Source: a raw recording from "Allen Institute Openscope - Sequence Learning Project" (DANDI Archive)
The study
Head-fixed mice on a running wheel passively watch three 2 s greyscale natural movie clips (A, B, C), while two-photon imaging covers four visual cortical areas at two depths each. Random-order sessions come before and after training sessions, in which A-B-C repeats for 50 min, followed by 20 min of random order. The study asks whether neurons come to predict a learned sequence.

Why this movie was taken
It is one of many recordings, not chosen for its content; an excerpt 47 min into a training session (repeats 471-481 of 500), with no earlier training session on record. Awake male mouse 684475, 102 days old, Cux2-CreERT2;Camk2a-tTA;Ai93(TITL-GCaMP6f); area PM, 275 µm deep. GCaMP6f in upper-layer excitatory neurons brightens when a cell fires. Left: fluorescence. Right: dF/F against each pixel's median in this clip, 0% (black) to +61% (white). 142 frames over 59.26 s, about 0.42 s apart, each averaging 4 raw frames; 1.21 µm per pixel. Clips run back to back: A starts at 2.7 s and about every 6 s after, B and C 2 and 4 s later. Running is logged as slow at about 27-36 s and 45-60 s, otherwise about 0. Motion-corrected and smoothed; flickering speckle is noise, and averaging hides fast timing.

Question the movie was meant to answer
Which cells change in brightness, when, and is there any consistent relation to the clips or to running?

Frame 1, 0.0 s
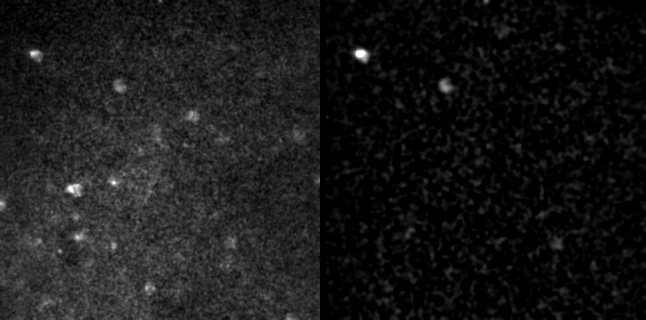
These are upper-layer excitatory neurons of PM, a higher visual area that receives input from V1 and elsewhere and is known from other work to be sensitive to visual motion and behavioural state. When one of them spikes, calcium enters through voltage-gated channels and binds GCaMP6f; the signal rises within tens of milliseconds and decays over several hundred, so each averaged frame reports recent bursts rather than single spikes. Firing in this layer is usually sparse, held down by local inhibition. After some 470 repeats of A-B-C, the order is highly predictable, so responses might be adapted, locked to a clip, or anticipatory; running could add arousal-related gain.

Now the mouse is still and, by the clip schedule, about 1.3 s into clip B. Most of the population is quiet, with only two neurons clearly above their own medians: one strongly, near or at the top of the dF/F scale, and a neighbour moderately. The neighbour's signal forms a crescent around a dimmer centre, consistent with a soma whose nucleus excludes the indicator. Several other somata glow in raw fluorescence yet are nearly absent from dF/F, so their brightness reflects baseline calcium or indicator level, not a new event. One frame cannot tie either active cell to clip B; that requires repetition across cycles.

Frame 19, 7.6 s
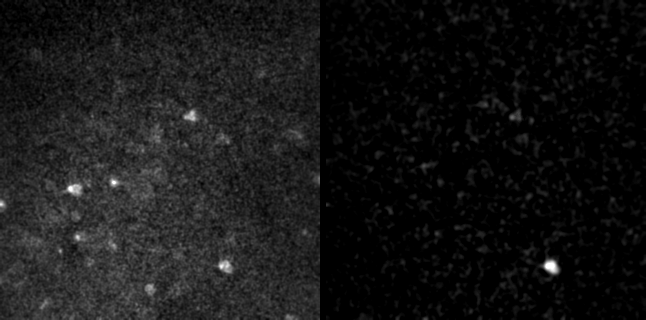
The active set turns over within seconds: different neurons fire brief bursts one after another while the mouse sits still, so running cannot explain them. The strongest cell from the first frame has fallen below a third of its signal by 1.3 s, as expected once spiking stops and calcium is cleared, and is still quiet at 6.3 s, late in the next B.

Its moderate neighbour gives the strongest burst of this interval at 2.9 s, about 0.2 s into A, clears through 3.8 s and fires again at 5.9 s, 1.2 s into B. It is therefore not selective for B alone, although the B burst matches its phase in the first frame. A small upper soma is active from 2.1 to 2.9 s, late in C and just into A. A soma at the field's edge brightens at 3.8 s together with a thin process, probably a dendrite, and has faded by 5.0 s. At 4.2 s, 1.5 s into A, a cell cut off by the lower margin and a few others rise together.

Now, about 0.9 s into C, a single neuron dominates, after only a weak signal around the A-to-B change. It was quiet throughout the previous C, so a fixed C response is not yet supported. This serial, sparse firing could reflect visual drive to different cells or ongoing cortical activity.

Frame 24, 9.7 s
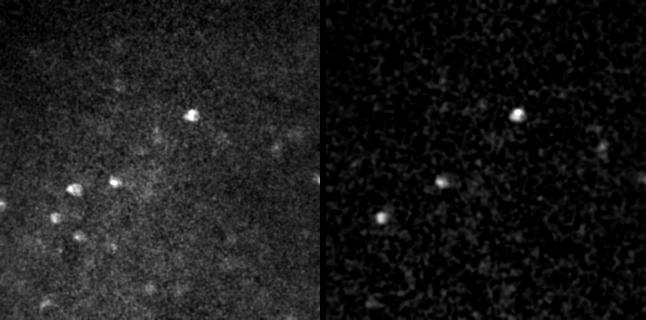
The population switches from one-at-a-time firing to a brief joint event. The neuron that dominated in C stops bursting: most of its signal is gone by 8.0 s, and a faint residue lingers to 8.8 s while calcium is cleared. The field is then nearly quiet through the end of C and the first half second of A. The small upper soma is an exception: it is weakly active at 8.0 and 8.8 s, spanning late C and A onset as it did one cycle earlier.

At 9.7 s, about 1.0 s into A, three separated neurons brighten together, the uppermost most strongly. The lowest of the three had been faintly raised since 8.8 s; the other two step up within one averaged frame. A weaker cell, faint at 9.2 s, is also active. A bright soma among them stays flat in dF/F, which argues against a focus shift.

The mouse is still, so running is not the cause. Shared input probably is, either from a feature partway through A or from a spontaneous network event. The delay does not suggest a response to clip onset. Recurrence near 15.7 s would favour A.

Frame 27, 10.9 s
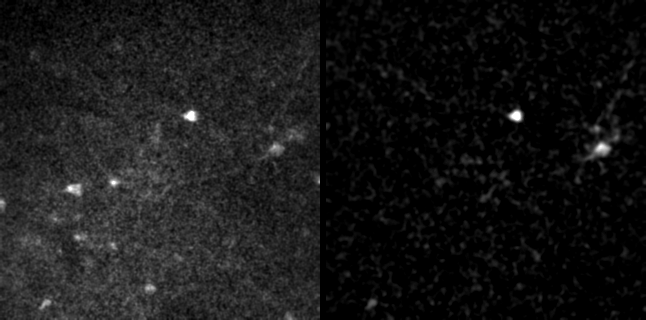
The joint event breaks up into staggered bursts, so its members were probably not held active by one lasting shared input. The lowest cell of the trio is nearly dark by 10.1 s and the middle one fades by 10.5 s, consistent with short bursts followed by calcium clearance. The uppermost keeps climbing, stays at the scale limit through 10.5 s and only then declines, suggesting it went on spiking. A crescent-shaped soma near the lower edge flares at 10.1 s and has mostly faded one frame later. Thin processes that brighten briefly at that time could belong to cells outside this plane.

By 10.9 s the weak neuron of the earlier event, dim again in between, fires strongly. Thin processes brighten with its soma, probably dendrites carrying calcium from back-propagating spikes. B began about 0.2 s earlier, so an onset response is possible, but averaging cannot exclude a start late in A. The mouse is still, so running is not the trigger.

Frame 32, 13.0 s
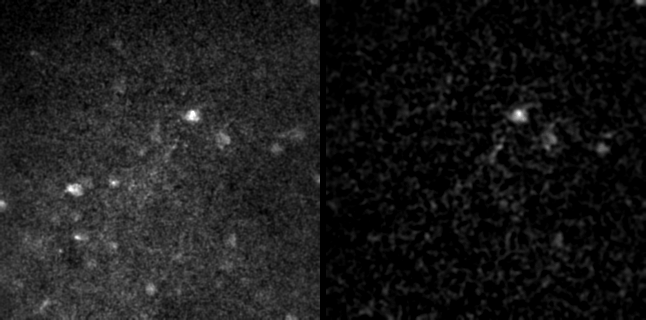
The population continues through overlapping bursts within B, then several neurons brighten around the start of C while the mouse stays still. The long-lasting cell from the A event fades into the background by 12.2 s. The neuron with lit dendrites remains strong until 11.8 s, then declines; its processes dim first, by 11.3 s. Thin dendrites, with more membrane per unit volume, probably clear calcium faster, while some further spiking sustains the soma.

The moderate neighbour from the first frame switches on again at 11.8 s, about 1.1 s into B, persists at 12.2 s and is nearly gone by 13.0 s. It has now been active 1.1-1.5 s into three successive B clips, which favours a feature in the middle of B over clip onset or offset.

At 13.0 s, about 0.3 s into C, a soma at the long-lasting cell's position brightens, with a weaker neighbour and a short process. Its broader, slightly offset profile could mean an overlapping cell rather than renewed firing. A cell cut off by the field's upper corner also rises; it had appeared weakly at 6.7 s, at the previous B-to-C change. Drive from the end of B, C onset or anticipation is possible; a match near 19 s would support a link to C.

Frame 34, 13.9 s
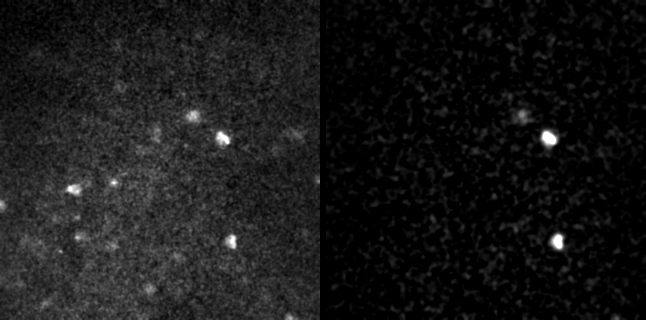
Activity in C passes from one neuron to two others, again as staggered bursts rather than one synchronous onset response. The soma that led at 0.3 s into C holds its level through 13.4 s and is faint by 13.9 s, as expected when spiking stops and calcium is cleared; the short process has already gone dark by 13.4 s.

Its weak neighbour jumps to the scale limit by 13.4 s, about 0.7 s into C, and is still there at 13.9 s. Continued spiking could hold it up, but clipping may hide the start of its decay. A more distant neuron is only moderate at 13.4 s and reaches the limit by 13.9 s, so it probably fired further spikes in between.

Previously bright somata elsewhere stay flat in dF/F, arguing against a focus shift, and the mouse is still. Successive features of C could recruit these cells in turn, but so could ongoing network activity; matching bursts near 19.4-19.9 s would favour C.

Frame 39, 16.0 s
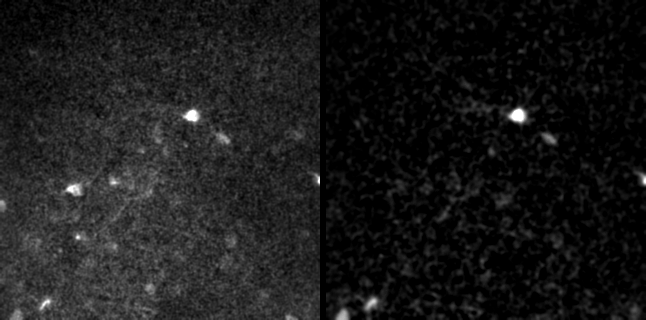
Firing passes from a C-active neuron to different cells within A, and part of the previous A pattern returns. The upper C neuron dims by 14.3 s, recovers at 14.7 s and peaks again at 15.1 s, so it probably fired a second burst around the C-to-A change. The lower C neuron mainly decays, as expected once spiking stops.

About 0.9 s into A, a soma at the field's edge lights up with a long dendrite, which has faded by 16.0 s while the soma is still bright. It occupies the place of the edge cell seen at 3.8 s, also about 1 s into A, and rose only weakly at 9.7 s in between.

By 16.0 s, about 1.3 s into A, the long-lasting cell's position jumps to the scale limit. Its compact profile, slightly offset from the diffuse glow lingering since C, favours two overlapping cells. The curved soma near the lower edge seen at 10.1 s brightens again. So does its neighbour, the margin cell that fired 1.5 s into A at 4.2 s and weakly at 10.1 s. These recurrences at similar clip times suggest A drive with variable strength, although the earlier three-cell event is not clearly repeated. The mouse is still.

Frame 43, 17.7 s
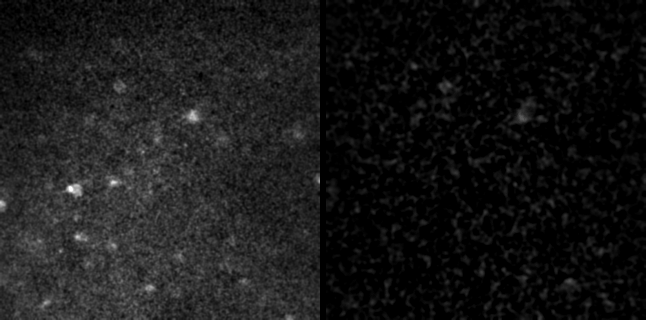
The late-A burst ends and the population falls nearly silent through the first second of B, as spiking stops and calcium is cleared. The neuron at the long-lasting cell's position stays at the scale limit at 16.4 s, drops sharply by 16.8 s and has lost its compact signal by 17.2 s. Its neighbour and the edge cell have largely faded by 16.4 s, while the curved soma near the lower edge declines more gradually. The long-lasting position has now been active late in two successive A clips, consistent with A drive, but this event started later and ended sooner, so any response varies in timing.

The broader, slightly offset glow remaining there at 17.7 s again hints at a second, overlapping cell. Two other somata rise only weakly, near the noise.

The strong early-B firing of the neuron with lit dendrites at 10.9 s has no counterpart here, which weakens the idea of a reliable B-onset response. The mouse is still throughout, so locomotion does not explain the quieting.

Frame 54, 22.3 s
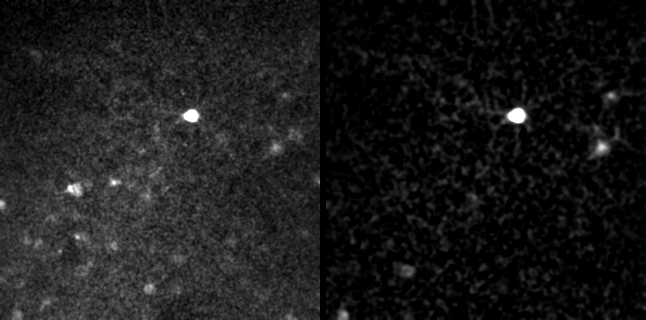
The population stays nearly silent through most of C, then activity builds during A. At 19.3 and 20.2 s, none of the neurons that fired so strongly in the previous C is clearly active, so those responses are not reliable. The cell at the upper corner does return at 18.9 s, just after C begins, its third successive appearance at the B-to-C change. The small upper soma rises from 19.8 s, late in C, peaks around 20.6-21.0 s and is gone by 21.4 s. It has now been active around the C-to-A change in four successive cycles, which supports drive from late C or anticipation of A.

About 0.7 s into A, two neighbouring neurons rise together, and by 22.3 s the lower one is stronger, so it probably kept spiking. The long-lasting cell's position rises at 21.9 s and reaches the scale limit by 22.3 s, about 1.6 s into A, with faint processes radiating from the soma, probably dendrites carrying calcium from a strong burst. It has now fired strongly late in three successive A clips, with onsets shifting by roughly a second. The margin cell that fired with it at 16.0 s joins again. Drive from A or anticipation of B is favoured over chance. The mouse is still, so running is not needed.

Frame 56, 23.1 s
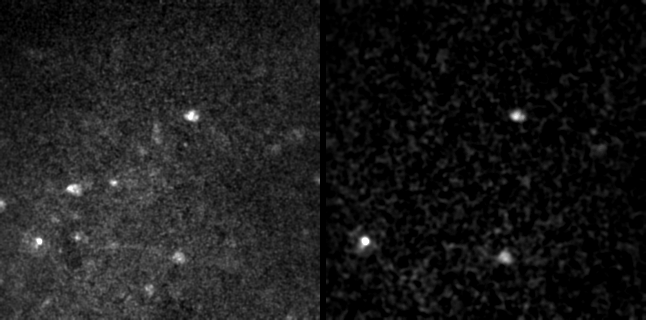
Activity passes from late-A neurons to two different cells as B begins. The cell at the long-lasting position stays at the scale limit at 22.7 s, though its radiating processes are already dark, then drops to moderate by 23.1 s. Spiking has probably stopped or slowed, with thin dendrites clearing calcium before the soma. The remaining signal has two lobes, which fits two overlapping cells but could also be one soma with uneven indicator. The neighbouring pair from A fades over the same interval, the lower cell leaving only a trace.

By 23.1 s, about 0.4 s into B, two separated sources rise from background within one averaged frame. One is a compact core in a dimmer halo, perhaps a thick dendrite crossing the plane or the cap of a soma, with out-of-focus light around it. The other looks like an ordinary soma and is only moderate. Their timing suits B-onset drive, but the previous B began quietly, so reliability is unproven. The mouse is still.

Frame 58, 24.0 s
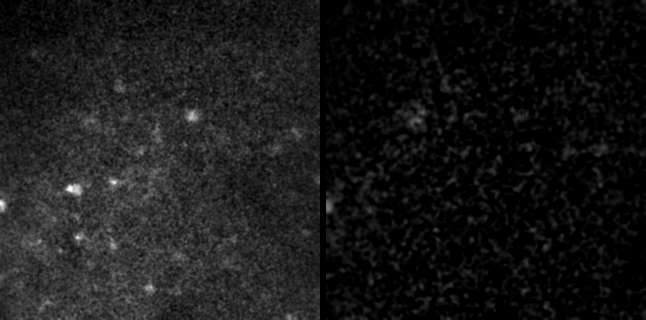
The two B-onset bursts prove brief, and by 1.3 s into B the population is nearly silent again, as calcium is cleared from cells that have stopped spiking. The compact source collapses from the scale limit to a trace of its halo within one averaged frame, while the ordinary soma that rose with it only dims by 23.5 s and is lost in background by 24.0 s. Such fast clearance favours a thick dendrite crossing the plane over a soma cap, since dendrites have more membrane per unit volume, though a shorter burst could also explain it. The cell at the long-lasting position finishes its decay too.

A soma at the field's edge becomes moderately active at 24.0 s, and a faint ring-like source elsewhere stays near noise. Other bright somata remain flat in dF/F, arguing against a focus shift. The previous B also quietened by this phase, which could reflect weak drive or inhibition, but two cycles cannot establish it. The mouse is still.

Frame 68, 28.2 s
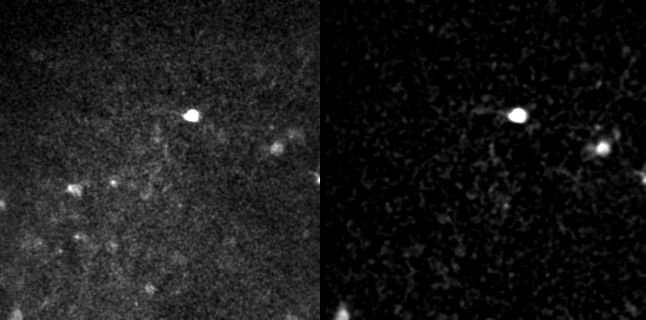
Several cells fire again at the clip phase where they fired before. The cell at the upper corner marks the B-to-C change at 24.8 s, for the fourth successive time. The small upper soma is active at 26.1-26.9 s, late in C and just into A, now in five successive cycles, all at rest until about this point.

The neuron at the long-lasting position fires strongly late in A for a fourth successive cycle. It climbs from 27.7 s and reaches the scale limit by 28.2 s, about 1.5 s into A; a faint process beside the soma is probably a dendrite. A diffuse source there had emerged by 25.2 s and held a moderate level from 26.1 to 27.3 s; the later compact core lies about 5 µm away, further support for two overlapping cells.

Two cells at the field's margins repeat too: the edge cell flares with its process at 27.7 s, 0.9 s into A, as at 3.8 and 15.6 s, and the lower-margin cell fires by 28.2 s, as at 4.2, 16.0 and 22.3 s. The neuron that showed lit dendrites rises by 26.9 s and strengthens by 28.2 s. Slow running began at about 27 s and may add gain, but the earlier A events occurred at rest. Drive from features of A is the simplest reading; anticipation of B remains possible for the later ones.

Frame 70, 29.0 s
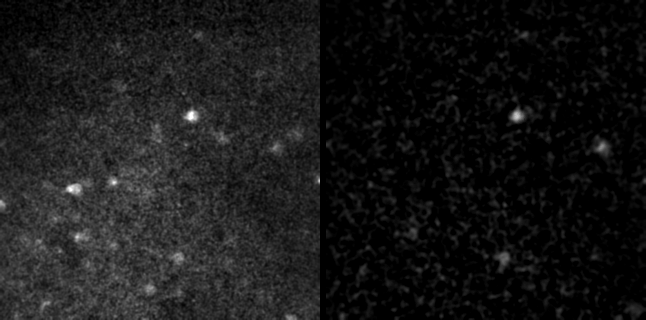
The late-A burst winds down as A gives way to B (about 28.8 s), although slow running continues; running alone therefore does not hold these neurons active. The two cells at the field's margins lose most of their signal by 28.6 s, within one averaged frame, which suggests short bursts followed by calcium clearance. The neuron that had been rising since A onset fades more gradually, to a dim remnant by 29.0 s.

The cell at the long-lasting position still reaches the scale limit at 28.6 s, but over a smaller core and without its faint process, then drops to moderate. Its decline thus probably began before B, placing most of its firing within A. This repeats the decay around earlier A-to-B changes, but cannot separate a late-A feature from anticipation of B.

About 0.3 s into B, a soma rises weakly, also becoming visible in raw fluorescence. It is the ordinary soma that fired 0.4 s into the previous B, now at about half the strength. The compact source that flared with it then stays dark. A B-onset response in this one cell is therefore possible, with variable gain and changing partners.

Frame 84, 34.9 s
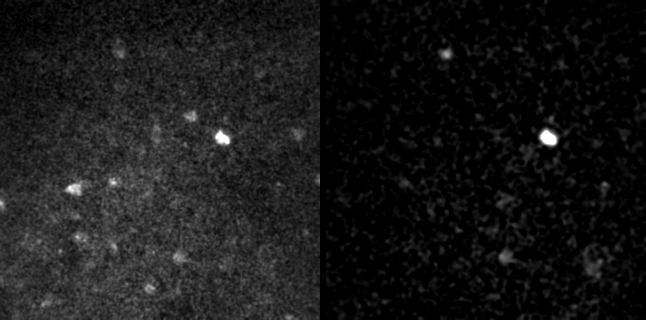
Firing stays sparse and serial during slow running: the population is nearly silent at 31.9 s, late in C, so running alone does not sustain activity. The neuron that was moderate in the first frame reaches the scale limit at 29.8 s, about 1.1 s into B, and leaves only a trace by 31.1 s as calcium is cleared. It fired at this phase of B in the first three cycles but hardly in the last two, so its timing recurs while its strength does not. Neurons in V1 show the same combination for repeated natural movies, stable episode times with unstable gain (PMC8397750).

The corner cell fires again at 30.7 s, and the small upper soma at 32.8 s gives its strongest response yet, spanning late C and A onset for a sixth cycle. By 34.0 s, late in A, a different upper neuron is active with two cells near the lower margin, one of them the cell that fired at this phase in earlier A clips; both are lost by 34.9 s. The cell at the long-lasting position gives only a weak signal at 34.0 s and then fades, so its late-A response persists in timing but not in size.

The upper C neuron, weakly active early in C at 31.1-31.5 s, is already strong at 34.5 s, about 0.3 s before B, and saturated by 34.9 s. Its burst therefore starts in late A, and B onset cannot be its trigger.

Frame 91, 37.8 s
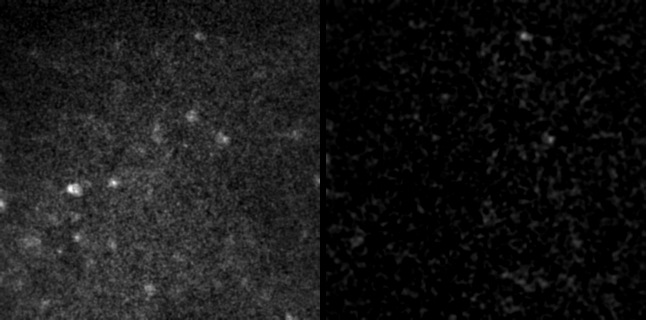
Firing peaks during B, then the population falls nearly silent in C. The upper C neuron stays at the scale limit through 35.7 s, about 1.0 s into B, and then declines gradually to a faint trace by 37.8 s. A tail of about 2 s is long for one short GCaMP6f burst, so either a few further spikes or a very large calcium load, hidden by clipping, probably prolongs it.

The upper neuron that had been fading instead returns to the limit by 35.3 s and is lost by 37.4 s, so it fired a second burst. A lower soma peaks with it, 0.6 s into B, and drops to near noise one frame later; it is the soma that fired early in the two preceding B clips. Just below the upper neuron, the mid-B neuron of earlier cycles is weakly active only at 35.7-36.1 s, 1.0-1.4 s into B, its usual phase. B drive with variable gain is thus plausible for these two, while the differing durations suggest that each cell's own spiking matters as well.

The corner cell fires at 37.0 s, at the B-to-C change as before. Running stops around 36 s, yet an earlier C was as quiet during running, so stopping need not explain the silence. The small upper soma rises weakly at 37.8 s, again in the second half of C.

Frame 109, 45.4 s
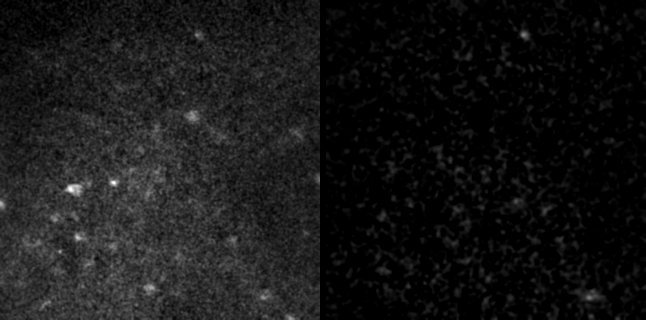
The population keeps mostly to weak, brief bursts while the mouse is still. The small upper soma continues its rhythm: it peaks at 38.2 s, late in C, and is active again from 44.1 to 45.0 s, from late C to 0.2 s into A, before fading at 45.4 s. That makes eight successive cycles, at rest and during running, so it is locked to this part of the sequence. Its onset more than half a second before A points to late C as the driver, though anticipation of A is not excluded.

At 40.3 s, 1.6 s into A, the whole field is almost silent. The long-lasting position gives no burst anywhere in this A, and the lower-margin cell is only faint. With the weak fifth cycle, this suggests that late-A responses vary or wane.

Two broad sources, one at the long-lasting position, rise together around 41.6 s, mid-B, are near noise at 42.9 s, and return at 43.7 s, mid-C. Their blurred outlines suggest cells just out of focus, perhaps sharing input unrelated to one clip. The upper C neuron is weakly active at 42.9-43.3 s, early in C as in some earlier cycles. A soma near the lower edge joins at 45.4 s, 0.7 s into A, as running resumes, leaving clip and arousal inseparable.

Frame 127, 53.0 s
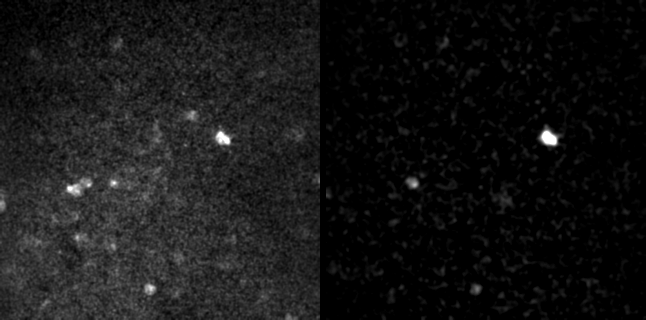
Slow running continues throughout, yet firing remains sparse and serial: the field is nearly silent at 47.9 s, mid-B, so arousal alone does not sustain these neurons. The cell that joined as running resumed is already dark by 46.7 s, while the strongest cell of the first frame fires again moderately at 46.2 s, late in A.

In early C, a lower neuron reaches the scale limit at 49.2 s and leaves only a trace by 50.4 s, consistent with a short burst and calcium clearance; it had dominated at the same phase of C at 7.6 s. Another soma flares at 48.8 s, dips and fires again at 49.6 s, and one at the field's margin flares around the C-to-A change. The corner cell fires at the B-to-C change, after a weak showing one cycle before.

The small upper soma peaks at 50.9 s, spanning late C and A onset for a ninth cycle. A lower-margin soma is active at 46.2-46.7 s and again at 52.5-53.0 s, both around the A-to-B change.

By 53.0 s, 0.3 s into B, the brightest neuron is the upper C neuron, weakly active early in C at 49.2-49.6 s. It was already rising at 52.5 s, in late A, as in the cycle where it burst at 34.5 s, so B onset did not trigger it. A second soma, weak during A, has strengthened alongside it.

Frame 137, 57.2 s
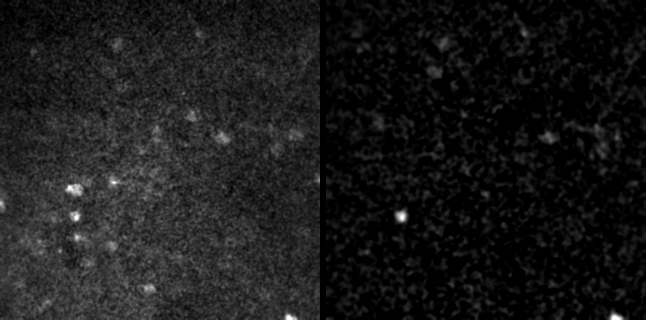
A strong burst late in B recruits one neuron's soma and dendrites, and activity then spreads to several cells in C. This neuron is only faint at 53.8 s, then reaches the scale limit by 54.2 s, about 1.5 s into B. Its long radiating processes brighten too, probably as back-propagating spikes open dendritic calcium channels. They are mostly dark by 55.1 s, while the soma declines slowly through 57.2 s, consistent with faster dendritic clearance and perhaps some continued spiking.

The upper C neuron falls to a moderate remnant by 53.8 s but is saturated again by 55.5 s, about 0.7 s into C, the phase at which it fired strongly at 13.4 s. A different upper soma, only weakly active early in the previous C, climbs from 55.1 s, saturates at 55.5 s and has mostly faded by 56.3 s. A soma at the lower margin joins by 55.9 s and stays bright into A.

The small upper soma that has marked late C throughout is weaker this time, about 20% at 56.7 s around the C-to-A change. Its timing thus holds for a tenth cycle while its amplitude varies, which fits drive from a feature of late C with fluctuating gain. Running continues throughout, so it does not explain these separate onsets.

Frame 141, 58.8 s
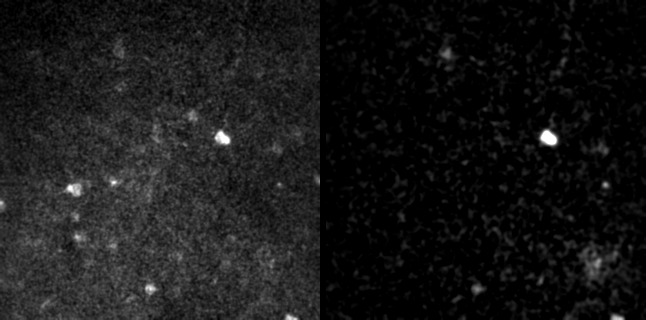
The population hands firing from brief bursts in A to one dominant neuron at the A-to-B change. A lower soma, bright at 57.2 s, is much dimmer by 57.6 s, just as the neuron that showed lit dendrites at 10.9 s flares about 0.8 s into A and then fades through 58.8 s, as expected of short bursts followed by calcium clearance. The lower-margin cell that has fired late in most A clips does so again at 58.0 s, 1.2-1.3 s into A.

The upper C neuron is weak until about 58.0 s, rises sharply by 58.4 s and saturates by 58.8 s, as B begins. Its rise thus precedes B, as at 34.5 and 52.5 s. Those three starts fit a feature at the end of A or anticipation of B, but most A clips brought no such burst, and it also fires early in C. The cell at the long-lasting position stays dark.

Another lower soma is active around this A-to-B change for a third successive cycle. The logged running speed has fallen to about 1 cm/s, averaged over 3 s, too coarse to time these onsets. The soma at the lower margin stays raised, and a diffuse glow at 58.8 s is probably out-of-focus cells or neuropil. This excerpt alone cannot separate learned prediction from visual drive.

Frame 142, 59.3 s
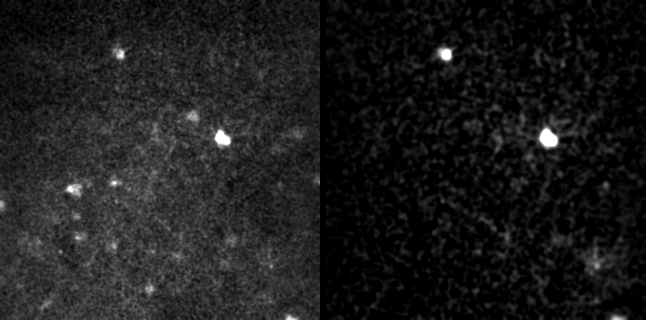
The upper C neuron keeps firing across the A-to-B change, and a second neuron joins it early in B. The first stays at the scale limit, but its saturated area grows by more than half. It therefore probably went on spiking after 58.8 s, so this burst straddles the transition, as its bursts around 34.9 and 53.0 s did. Faint processes appear beside the soma, perhaps dendrites filling with calcium, although a mild brightening across the whole field makes them hard to separate from neuropil.

An upper soma, only weak as B begins, reaches the limit by about 0.5 s into B. It was also at the limit about 0.5 s into B at 35.3 s, but it had begun firing in A that time and was silent early in the B clips between, so any B drive is unreliable.

A lower soma that was active around the A-to-B change fades to background as calcium clears, and the diffuse glow weakens only slightly. The running record, averaged over 3 s, cannot time changes this fast. The excerpt ends with sparse firing in which the brightest cells are not the ones most tightly tied to the clips.

